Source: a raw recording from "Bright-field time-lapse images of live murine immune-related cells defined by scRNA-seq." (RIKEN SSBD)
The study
The depositors filmed single live mouse cells without labels, then isolated each with an automated cell picker and profiled it by single-cell RNA sequencing, which gave its type. One set covers three cell lines (T cell, leukemia, hematopoietic progenitor); another covers primary blood CD4+ T, CD8+ T and B cells.

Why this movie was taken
It is one of many recordings in a collection pairing a cell's appearance over time with its sequenced type; it was not chosen for any event. This cell was assigned to the hematopoietic progenitor line; the three lines were apparently imaged as a mixture (inferred from the file name). Single panel, greyscale bright field, one focal plane, Nikon Ti2-E, 20x objective. Brightness is optical contrast and depends on focus; there is no reporter. 30 frames, 1 min apart, 0 to 29 min. The 32 x 32 µm crop was enlarged 4x (0.08 µm per pixel as shown), with fixed contrast. It appears re-centred on the cell in each frame, so travel cannot be read. No treatment or stimulus is recorded; medium, temperature and substrate are unknown. No scale bar or clock is printed.

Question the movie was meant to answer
What do the outline, size and internal contrast of this unlabelled cell look like over 29 min, and do they change?

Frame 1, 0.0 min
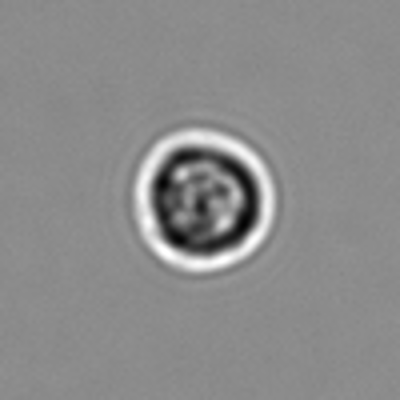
This is a single suspended blood-lineage cell from a mouse hematopoietic progenitor line, typed afterwards by its transcriptome. Progenitors of this kind typically carry a large nucleus in a thin shell of cytoplasm, and an actomyosin cortex under the membrane works against internal pressure to round the cell when it is not gripping a surface. The same cortex can soften locally and let the membrane bleb, ruffle or extend a protrusion within a minute or so, so filming each minute for 29 minutes asks whether this cell holds its shape, remodels, divides or fails. Nothing is labelled; contrast comes from refractive index and focus.

At the start the cell is compact and nearly round, roughly 9–10 µm across allowing for the optical halo, with slightly flattened stretches of its margin but no bleb, uropod or lamellipodium. That suggests cortical tension is dominating and adhesion is weak. The continuous, sharply refracting border fits an intact membrane around dense cytoplasm, as expected of a living cell, though one frame cannot prove viability. The mottled interior probably combines nuclear texture, such as chromatin and nucleoli, with organelles or granules above and below it; no nuclear boundary can be assigned. No cleavage furrow or metaphase plate is evident.

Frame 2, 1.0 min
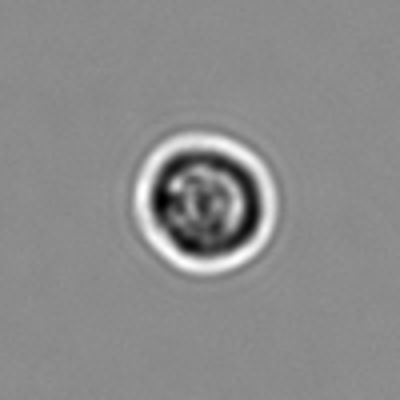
The progenitor turns almost as a unit through the first minute while keeping its rounded shape and size, as a cell that does not grip a surface firmly can do. The compact bright spot near the periphery, the dark mark in the border beside it and the mottling inside all swing the same way, by about 18°, and once that turn is allowed for most of the interior matches the first frame. The new look of the texture, including the arc on the side away from the spot, is therefore mainly rotation in the plane of view. Medium flow or a pull on a weak contact could turn the cell; neither can be seen here.

The outline shows no swelling, shrinkage or blebbing, so the cortex still appears to balance internal pressure. One flank looks a little straighter than before, perhaps from a small local difference in cortical tension, but the change is too small to call a protrusion or a retraction.

The spot is probably a granule, vesicle or other refractile organelle. Because it moves with the border and its neighbours, this minute gives no evidence that motors carried it through the cytoplasm.

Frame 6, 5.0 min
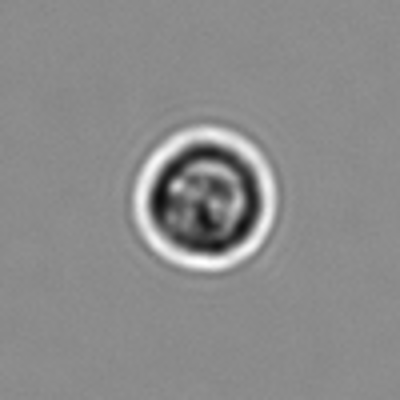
The progenitor rocks on the spot and then holds its orientation while its margin stays restless. By 2 min it has turned about another 26° the same way, with the bright spot and the dark border mark moving together; by 3 min it has swung back by roughly 20–25°, and from 3 to 5 min it stays within a few degrees. A freely drifting cell would have no reason to return, so a weak contact may be holding it, though chance turning by the medium could do the same.

Shallow corners and flattened stretches form and smooth out within a minute or two, while overall size stays the same. The flank next to the spot is the most changeable: its dark border fades at 2 min, is restored at 3 min, is briefly notched at 4 min and is continuous again by 5 min, while an angular corner on the neighbouring margin softens. Some of the change up to 3 min is the turn itself, but the notch at 4 min forms and heals in a cell that is not turning, which fits a small local change in cortical actomyosin tension or a low ruffle seen edge-on. No bleb or lasting protrusion forms, and nothing indicates polarisation for crawling.

Inside, a dark patch becomes distinct near the centre by 3 min and persists. The contents look alike from 3 to 5 min, so organelles move little over these minutes; the patch cannot be identified without a label.

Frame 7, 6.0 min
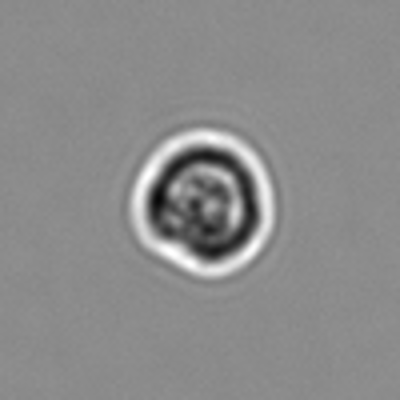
The progenitor now departs more clearly from roundness: one sector of its cortex flattens and dents slightly inward within a minute, leaving a blunt shoulder between the dent and the granule-like spot. The dark border is interrupted at the dent, while the rest of the margin stays smooth and overall size barely changes, so the cell appears to have redistributed its contents rather than swollen or shrunk. Local actomyosin contraction could pull the dent in, or a weaker neighbouring cortex could let cytoplasm push out as a low lobe; one step cannot separate these. A slight tilt bringing an existing dent into profile is also possible, but a focus change alone would not readily produce such a one-sided deformation.

The dent is one-sided and no chromosome plate is visible, so it gives no evidence of cleavage. Inside, the spot dims and the elongated dark patch now reads as separate smaller patches, probably from local displacement, tilt or a change in focal depth.

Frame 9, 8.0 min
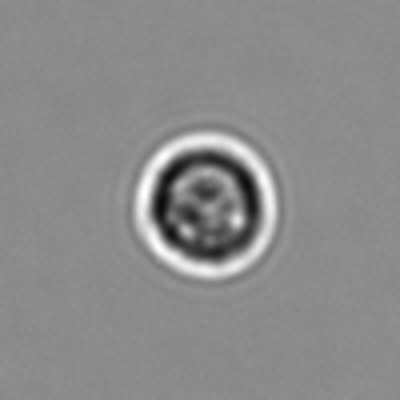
The progenitor pulls itself back to a rounded shape within two minutes, so the dent was a passing deformation. Recovery comes in two steps. By 7 min the shoulder has been drawn in and the dark border is continuous again, leaving a straight flank between blunt corners; by 8 min the corners have rounded off and only a faint flattening remains. Overall size barely changes, which argues against net swelling or shrinkage. This fits a cortex that reseals a local imbalance: actomyosin probably retracts the low lobe while internal pressure fills out the dent. A small tilt could hide a remnant, but the stepwise smoothing favours real rounding. The recovery also weakens any reading of the dent as the start of sustained polarisation or cleavage.

Inside, two broad dark patches now stand apart and persist from 7 to 8 min, with compact bright spots near opposite sides of the periphery by 8 min. The contents were probably displaced as the cell re-rounded, though focus may contribute, and neither patch can be called nuclear.

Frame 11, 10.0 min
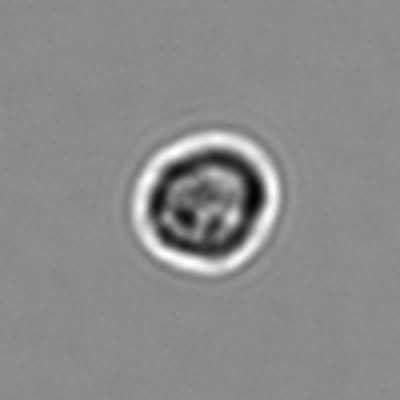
The progenitor's re-rounding was only a pause: its cortex deforms again, now in several sectors at once. The cell is still nearly round at 9 min, apart from a short gap in the dark border beside one of the peripheral bright spots. By 10 min it is blunt-cornered and polygonal, with at least three flattened or slightly concave stretches. Overall size stays similar and the border is continuous again. Patches of actomyosin contraction probably draw in the flat stretches while pressurised cytoplasm bulges between them; low ruffles seen edge-on could look similar. Because the flattening is spread around the margin, it shows no stable front and rear and no paired furrow.

Inside, one dark patch persists and becomes more compact, a second sharpens near the other bright spot, and the patch farthest from them turns diffuse. By 10 min that bright spot and the two dark patches have shifted together by about half a micrometre relative to the outline. Contents pushed sideways as the outline deforms would do this, and so would a small turn of the cell; one step cannot separate them.

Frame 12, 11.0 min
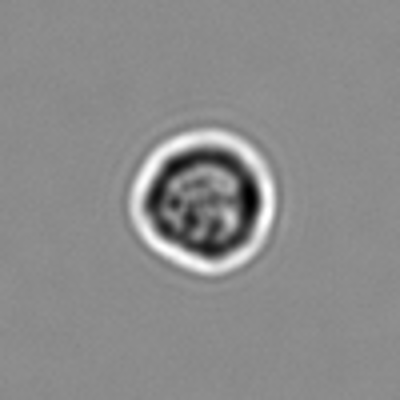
The progenitor keeps its angular shape but moves the deformation around its margin, so the cortical imbalance is shifting rather than fixed. The concave stretch opposite the persistent bright spot largely fills out within the minute, while the flank beside the compact dark patch straightens and dips slightly inward, sharpening the corners at its two ends. Overall size stays similar and the dark border unbroken. Probably actomyosin tension relaxes in one patch as it rises in another, and pressurised cytoplasm is pushed into the corners; a slight tilt could exaggerate the new angles. No corner grows into a bleb or protrusion, so there is still no sign of a lasting front.

Inside, the compact dark patch shrinks and a separate small dark spot appears near the neighbouring margin, while the patch by the bright spot stays put. Organelles may be jostled apart as that flank draws in, but material entering focus would look the same, so this need not be a patch splitting.

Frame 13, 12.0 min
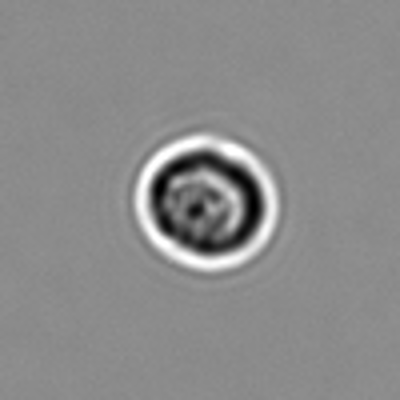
The progenitor loses its sharpest corner within the minute and opens a new dent on a previously smooth stretch of cortex, while the flank that dipped inward a minute earlier stays slightly drawn in. Roughly opposite that flank, the margin now notches inward beside a low peak. Actomyosin tension has probably risen in a second patch without easing much in the first, although a small fold or ruffle seen edge-on could make the same notch. The two indentations face each other, but both are very shallow, about 0.1 µm or less, and no chromosome plate or separated sets are evident, so there is little reason to call them a furrow.

The projected diameter falls by about 3%, mostly across one axis, and the dark border is broader and darker. The cell may be rounding up taller at constant volume, but a focus change would do the same, so shrinkage is not established.

Inside, one compact dark patch now stands near the centre, and a bright arc lines the border where the persistent bright spot had been. Contents were probably displaced as the cortex moved, but the patches cannot be matched reliably across this step.

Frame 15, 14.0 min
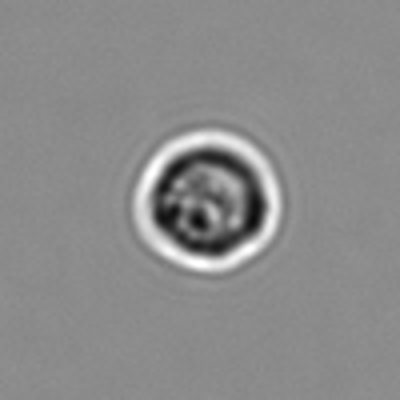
The progenitor draws in the same flank again and then releases it, so its deformation returns to one stretch of cortex rather than only moving on. By 13 min the notch of 12 min has smoothed out, while the flank opposite it, already drawn in at 11 and 12 min and the site of the dent at 6 min, dips further beside a blunt corner. By 14 min that flank has largely filled out, after about three minutes, and a shallow dent has opened on the other side of the corner. Actomyosin tension is probably rising and relaxing in neighbouring patches, with pressurised cytoplasm held in the low bulge between them. Three frames cannot show whether this is a travelling cortical wave, and a slight tilt could contribute. The two dents are not simultaneous and opposed, so they do not form a furrow.

The outline has regained most of the size lost at 12 min, which argues against lasting shrinkage.

Inside, the central dark patch breaks into mottling, then a compact dark body with a brighter rim appears nearer the corner. It could be a vesicle or other organelle displaced or brought into focus; the softer border at 14 min suggests focus did change.

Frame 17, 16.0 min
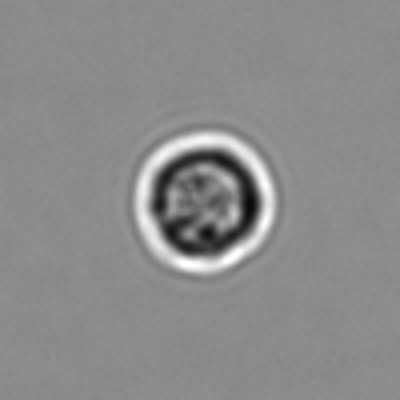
The progenitor keeps one patch of cortex indented while others deform and recover. The shallow dent seen at 14 min is still present at 15 and 16 min. Meanwhile, the neighbouring flank, rounded at 14 min, straightens by 15 min between two blunt corners, then largely rounds out by 16 min. Probably actomyosin tension is sustained at the dent and rises only briefly beside it; a standing membrane fold could also hold the dent. It does not deepen and has no opposing partner, so it is not a furrow. Overall size barely changes.

Inside, much of the contents swings round by roughly 15° between 14 and 15 min, then settles. The dent does not move with them, so either the interior shifted beneath the cortex or, in a partly turned cell, fresh cortex was drawn in at the same place. The compact dark body is less distinct at 15 min, and a similar one lies near the margin by the dent at 16 min, where the turn would have taken it, so it is probably the same organelle. The finely mottled area away from it could be an off-centre nucleus, but remains unproven without a label.

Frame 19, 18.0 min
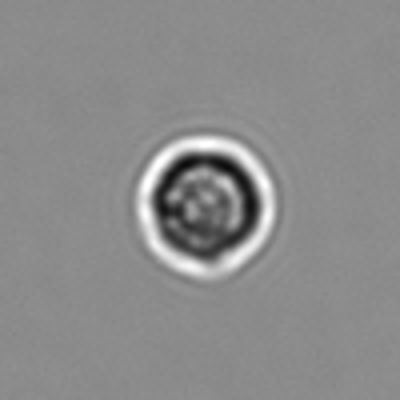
The progenitor releases its longest-held dent and then gathers the neighbouring cortex into a low, blunt peak. By 17 min the dent has filled out to a nearly straight flank, so its hold lasted about three minutes and it was not a permanent fold. By 18 min this flank and the one across from it are both straight and meet at the peak, while the opposite half of the cell stays smoothly rounded. Actomyosin tension probably flattens both flanks and squeezes cytoplasm into the weaker cortex between them; a small ruffle seen edge-on could look the same. The peak is too low, and only one frame old, to call a bleb or a leading edge, and overall size barely changes.

Inside, the compact dark body keeps its place near this margin through 17 min, then is lost, whereas a dark patch at the adjoining side persists. The body may have been displaced or left focus. A rounded mottled area partly edged by a bright arc is now clearer, which modestly strengthens the nucleus idea without proving it.

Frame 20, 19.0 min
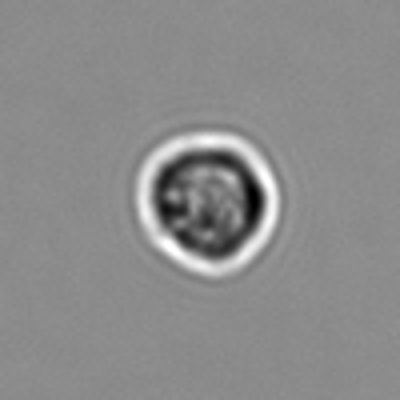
The progenitor keeps its low peak for a second minute, a little blunter but no lower, while deformation spreads into the half of the cortex that was still round. The peak stands slightly farther out from the mean outline than before, so the cell is not yet pulling it back, though it is too low to call a bleb or a leading edge. The flank between it and the persistent dark patch dips slightly inward, the same stretch that was drawn in from 11 to 13 min. On the opposite side the margin straightens and ends in a new blunt corner, where the dark border thickens. Actomyosin tension has probably risen in several patches again, as at 10 min, pushing cytoplasm into the corners between them; a slight tilt could thicken the border on one side. The outline is marginally wider and no shorter, a difference too small to show a volume change, and no paired furrow forms.

Inside, the dark patch and the bright spots flanking it hold their places, which argues against rolling. The mottled area loses its rounded edge and a small dark spot appears in it, so the modest support for a nucleus there weakens again.

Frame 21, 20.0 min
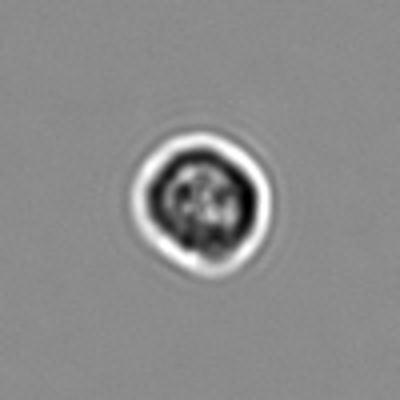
The progenitor's peak persists for a third minute and becomes a low, pale lobe set off by a sharp notch at one side of its base. The dark border thins over the lobe but stays strong elsewhere, and dark patches lie just inside it. Probably the cortex has weakened or partly detached there, so internal pressure pushes clear cytoplasm out as a small, bleb-like bulge while organelles stay behind. A low ruffle or fold seen obliquely could look the same, and the lobe barely extends beyond the earlier outline, so a true bleb is not established. The flank opposite the notch has straightened between two corners, in keeping with raised tension there. The notch has no clear partner across the cell, so it is not a furrow.

Inside, the dark patch by the margin and its flanking bright spots are no longer recognisable, and two separate dark spots stand deeper in. So broad a rearrangement makes some rolling or a focus change plausible during this minute.

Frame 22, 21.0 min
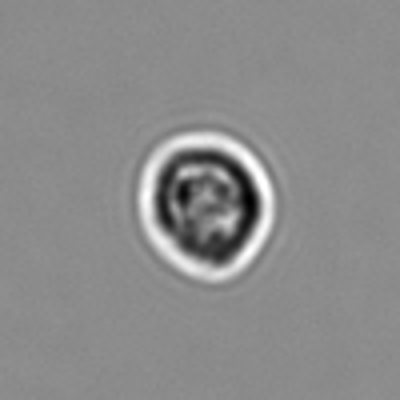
The progenitor keeps its lobe for another minute but turns it into part of the main body. The sharp notch at its base smooths out, the dark border now runs around the tip, and darker material fills what was pale. In blebs of other cells, actin and myosin reassemble under the bare membrane within about a minute, and that may be happening here as denser cytoplasm flows in. A low ruffle or fold smoothing out, or a small focus change, could look similar, so a healed bleb remains a guess.

The lobe is not pulled back: two straight flanks converge on a blunt tip, the outline lengthens slightly toward it, and the rest of the margin rounds off. This is the most one-sided shape so far, but one tapered end does not establish a crawling front, and loss of the notch further weakens any furrow reading.

Inside, the two deep dark spots and the bright patch near the lobe stay roughly in place, so there was little rolling during this minute.

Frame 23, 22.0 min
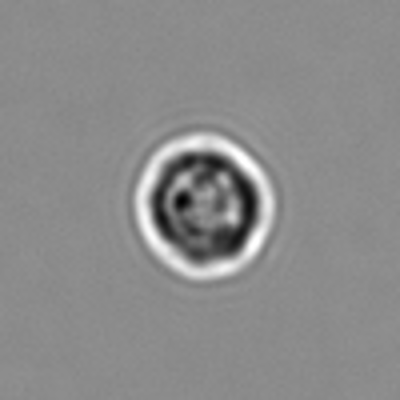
The progenitor turns by about 16° within the minute and blunts its taper as it goes. The dark spot near one flank, the bright patch near the opposite flank and the dark material behind the former tip all swing the same way by similar angles. One of the two low corners now present lies where that turn would carry the old tip, so the tip has probably become this corner while a second corner formed beside it, with a shallow dent between them. The half that had been smoothly rounded now has flattened flanks as well. Actomyosin tension has probably risen in several patches, as at 10 and 19 min, and drawn the taper in, so the tapered end was not becoming a crawling front. The outline shortens along the old taper without a clear change in overall size, which fits redistribution. The dent is shallow and has no matching partner, so it is not a furrow.

Inside, the spot that swung along its flank becomes rounder and sharper, while the other deep spot blurs, perhaps because the turn was not purely in the plane of view. The sharper spot could be a vesicle or dense organelle.

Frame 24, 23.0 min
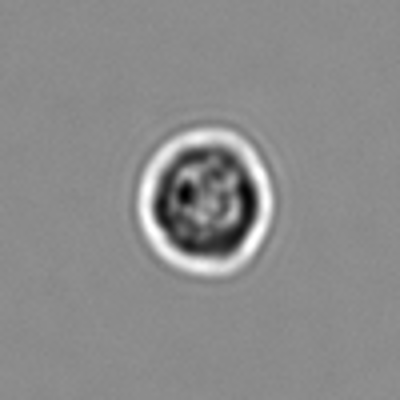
The progenitor turns back by about 12°, undoing most of the last minute's swing, and closes the dent between its two low corners. The sharp dark spot, the mottling and the border all swing back together, and the corner that probably descends from the old tip returns close to where the tip was at 21 min. Turning one way and then back again, as in the first three minutes, would fit a cell rocking on a weak contact, though medium movement could also do it.

The cortex between the corners now forms one broad, nearly flat base: the corner nearer the dark spot is absorbed into a smooth curve, while the other persists where the base meets a straight flank. Farther along that side, another stretch straightens, leaving a blunt bulge between the two, while the half nearest the spot rounds off. Actomyosin tension probably eased across the dent, letting internal pressure fill it, and stayed higher along the straight flanks. There is no clear volume change, bleb or furrow.

Inside, the dark spot lengthens slightly as it swings. The broad dark patch by the corner now runs into a dark band along the base; cytoplasm may have filled in behind the flattened cortex, though a small tilt or focus change could merge them too.

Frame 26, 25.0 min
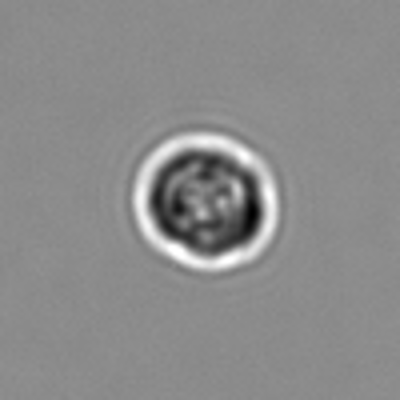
The progenitor rounds off briefly, then tightens its cortex again in several places, while turning by about 15° in each of the two minutes. By 24 min the corner beside the flat base fills out and most of the margin is smooth. Within the next minute, two shallow dents open at the base with a low bulge between them, and a third appears on the flank across the cell. Actomyosin tension probably eased and then rose in separate patches, pushing cytoplasm into the gaps between them. The cell shortens along its former long axis and widens across it, which fits redistribution rather than a volume change.

One basal dent now lies roughly opposite the flank dent. Both are shallow, a third dent is present, and no separated chromosomes are evident, so cleavage remains unlikely unless the pair deepens.

Inside, the sharp dark spot fades and moves down its flank toward the base, while the dark band moves off the base and up the opposite flank. Movement in opposite directions on the two sides is what rotation in the plane of view produces, so the whole cell has turned about 30° since 23 min, past its position at 22 min. This explains most of the internal change up to 24 min; by 25 min the match is poorer, so some displacement, tilt or focus change adds to it.

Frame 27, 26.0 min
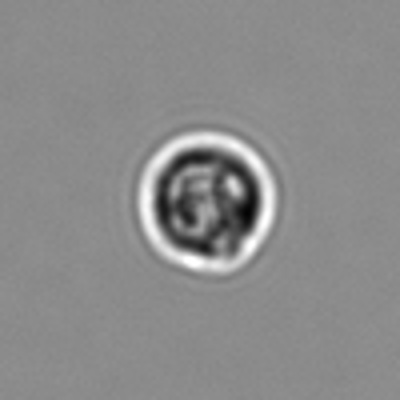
The progenitor smooths most of its cortex within the minute and confines the deformation to one small lobe at the base. The flank dent across the cell has filled out, so the possible paired constriction did not deepen and cleavage loses its best support so far. The low basal bulge has become a narrower corner nearer the dark band, between one straight flank and one slightly dented one. The dark border thins over its pale tip, much as in the lobe at 20 min. Probably tension in the two flanks squeezes clear cytoplasm into weaker cortex between them; a small bleb or a ruffle seen obliquely would look alike. The outline is narrower and a little longer toward the lobe, which fits redistribution.

Inside, the dark band keeps its place by the margin, but the dark spot lengthens and moves nearly 1 µm farther toward the base, and a bright patch near the opposite flank moves about 10° in the same turning sense. A small further turn together with local displacement would account for this. A bright arc again edges a rounded area around the spot, modestly reviving the off-centre nucleus idea, though a focus change could also sharpen it.

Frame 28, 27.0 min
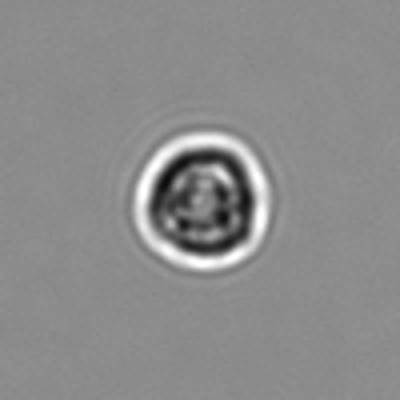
The progenitor takes its pale basal lobe back within a minute and replaces it with a broad, low bulge, so the lobe did not become a lasting protrusion. The dark border now runs unbroken and thick around the base, with a shallow flattening on either side of the bulge, and the flank next to it has straightened or dipped slightly down to a blunt corner. Actin and myosin may have rebuilt under a small bleb and drawn it in while tension rose along that flank; a ruffle folding back or turning out of profile would look similar. Overall size is nearly unchanged, and the shallow dents form no furrow.

Inside, the long dark spot and the marginal band are no longer recognisable. Several compact dark spots now surround a paler, mottled centre, partly edged by a bright arc. Such a broad change makes tilt, rolling or a focus shift likely, alongside organelle movement. The centre could be the nucleus, but the earlier off-centre placement now looks less secure.

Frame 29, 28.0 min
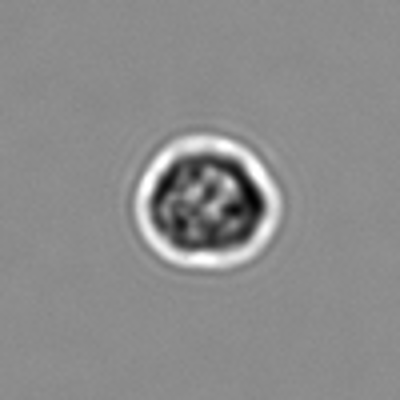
The progenitor shifts its deformation around the margin again: the broad basal bulge flattens into a faint dent, while the neighbouring flank that had been straight or slightly dipped pushes out into a blunt corner. Straight stretches now lead into that corner from both sides, and the far shoulder flattens too. Actomyosin tension has probably risen across the base and eased along the old flank, so pressurised cytoplasm moves into the weaker sector; a slight turn could sharpen the corner. The cell widens toward the corner by about 0.8 µm and shortens across it by about 0.7 µm, a near-equal exchange that fits redistribution better than swelling. The corner keeps a thick dark border, unlike the pale lobes at 20 and 26 min, so it does not resemble a fresh bleb. No paired furrow forms.

Inside, two compact dark spots appear to persist, the one nearer the corner shifting toward it, consistent with contents moving that way. The pale centre breaks into bright and dark patches, weakening its reading as the nucleus, though focus may contribute.

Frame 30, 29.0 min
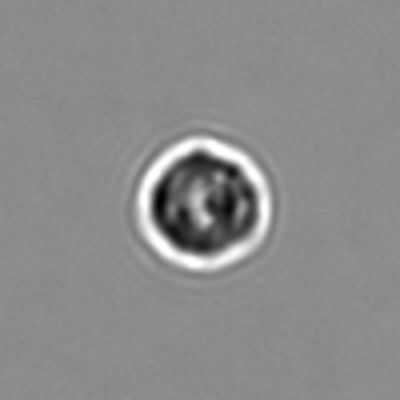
The progenitor draws in to its smallest outline of the movie within the last minute, while withdrawing its side corner and raising a small peak opposite the base. The former corner becomes a smooth curve, the faint basal dent fills out into a blunt bulge, and slight concavities appear beside the new peak and between the base and the old corner. The cell loses about 0.8 µm along the corner axis and regains about 0.5 µm across it, so its projected area falls by roughly 7% and redistribution in the plane of view does not cover the change. Actomyosin tension has probably risen over the old corner and eased at the base and peak. A general rise in tension could also round the cell up taller at constant volume; true shrinkage would look the same from above. The border is brighter outside and broader within, so focus changed too and may account for part of it. The concavities do not form a paired furrow.

Inside, the cell looks darker, and an elongated pale region lies between dark patches that cannot be matched confidently to earlier ones. Tilt is plausible, and the nucleus remains unidentified.

Over 29 minutes the cell has kept its size within a few percent until this last frame, where the projected area is some 10–13% below the start. Its border looks intact, and it shows no division, lasting polarity or obvious failure, although one frame cannot show whether the final contraction would reverse. Its restlessness suggests a living, contractile cell held by weak adhesion.

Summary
This suspended mouse hematopoietic progenitor probably holds its rounded shape by balancing internal pressure against an actomyosin cortex. Local differences in tension would then dent some sectors and push cytoplasm into others. Neither actomyosin nor pressure is labelled, so this mechanism is inferred.

The cell began compact and nearly round and rocked in place: it turned about 45° in two minutes, swung partly back by 3 min, and then held its orientation for several minutes. A one-sided dent at 6 min smoothed out by 8 min. Several sectors flattened at 10 min. Dents then appeared and recovered, some within a minute, others lasting about three (11 to 13 and 14 to 16 min). The strongest returned to one flank (6–7, 11–13, 19–21 and 25 min). A low peak at 18 min became a pale lobe at 20 min and a taper at 21 min, which blunted to a corner by 22 min. The cell rocked again from 22 to 25 min. Possible paired dents at 25 min did not deepen. A second pale lobe, at 26 min, was gone by 27 min. At 29 min a small peak stood opposite the base and the outline was at its smallest. No nucleus could be identified. The cell showed no division, lasting polarity or obvious failure.

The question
The movie answers this clearly for outline, reasonably for size and only partly for internal contrast. The outline stays compact but does change: nearly round at 0 min, polygonal at 10 min, peaked toward the base at 18 min, flat-based at 23 min and peaked on the opposite side at 29 min. Projected diameter, taken to the border, stays near 8.5–9 µm until 28 min, then falls to 8.2–8.4 µm at 29 min, some 10–13% less area than at the start. The drop is larger than the changes that go with border brightness elsewhere in the movie, so focus alone probably does not explain it, but it rests on one frame. Volume cannot be measured from one plane. The interior is mottled throughout and looks darker at 29 min. Several apparent rearrangements (1–3 and 22–24 min) are mainly rotation of the cell in the plane of view; at others, organelle movement, tilt and focus cannot be separated. One cell cannot show which features typify this line; another cell of the line was visibly more ruffled.

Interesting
1. The cortex deforms repeatedly without settling on a front, yet favours one place: the strongest dents return to one flank, and peaks and pale lobes return beside it near the base (18–21 and 26 min). A second cell of this line, filmed the same way, deformed at least as much without such a preference, so an optical cause is unlikely. A weak cortical site, a weak contact or an early uropod could explain it. Confidence is moderate for the preference and low for the cause. Membrane, actin, myosin and ezrin markers with a surface fiducial, imaged every few seconds with and without a myosin inhibitor, would test it and would also show any travelling wave.

2. The cell turns and swings back (0–3 and 21–23 min) and holds its orientation in between. I am fairly sure of these turns, because border and contents move together. A weak tether is a guess; medium movement is the alternative. Imaging the contact zone, or cells on non-adhesive and adhesive surfaces, would decide.

3. The outline contracts and the interior darkens at 29 min. This could be rounding up taller, true volume loss or partly focus. Confidence is low, because it is the last frame. A longer recording with three-dimensional imaging would separate these, and nuclear and organelle dyes would show whether the broad internal changes at 20 and 27 min are flow or tilt.

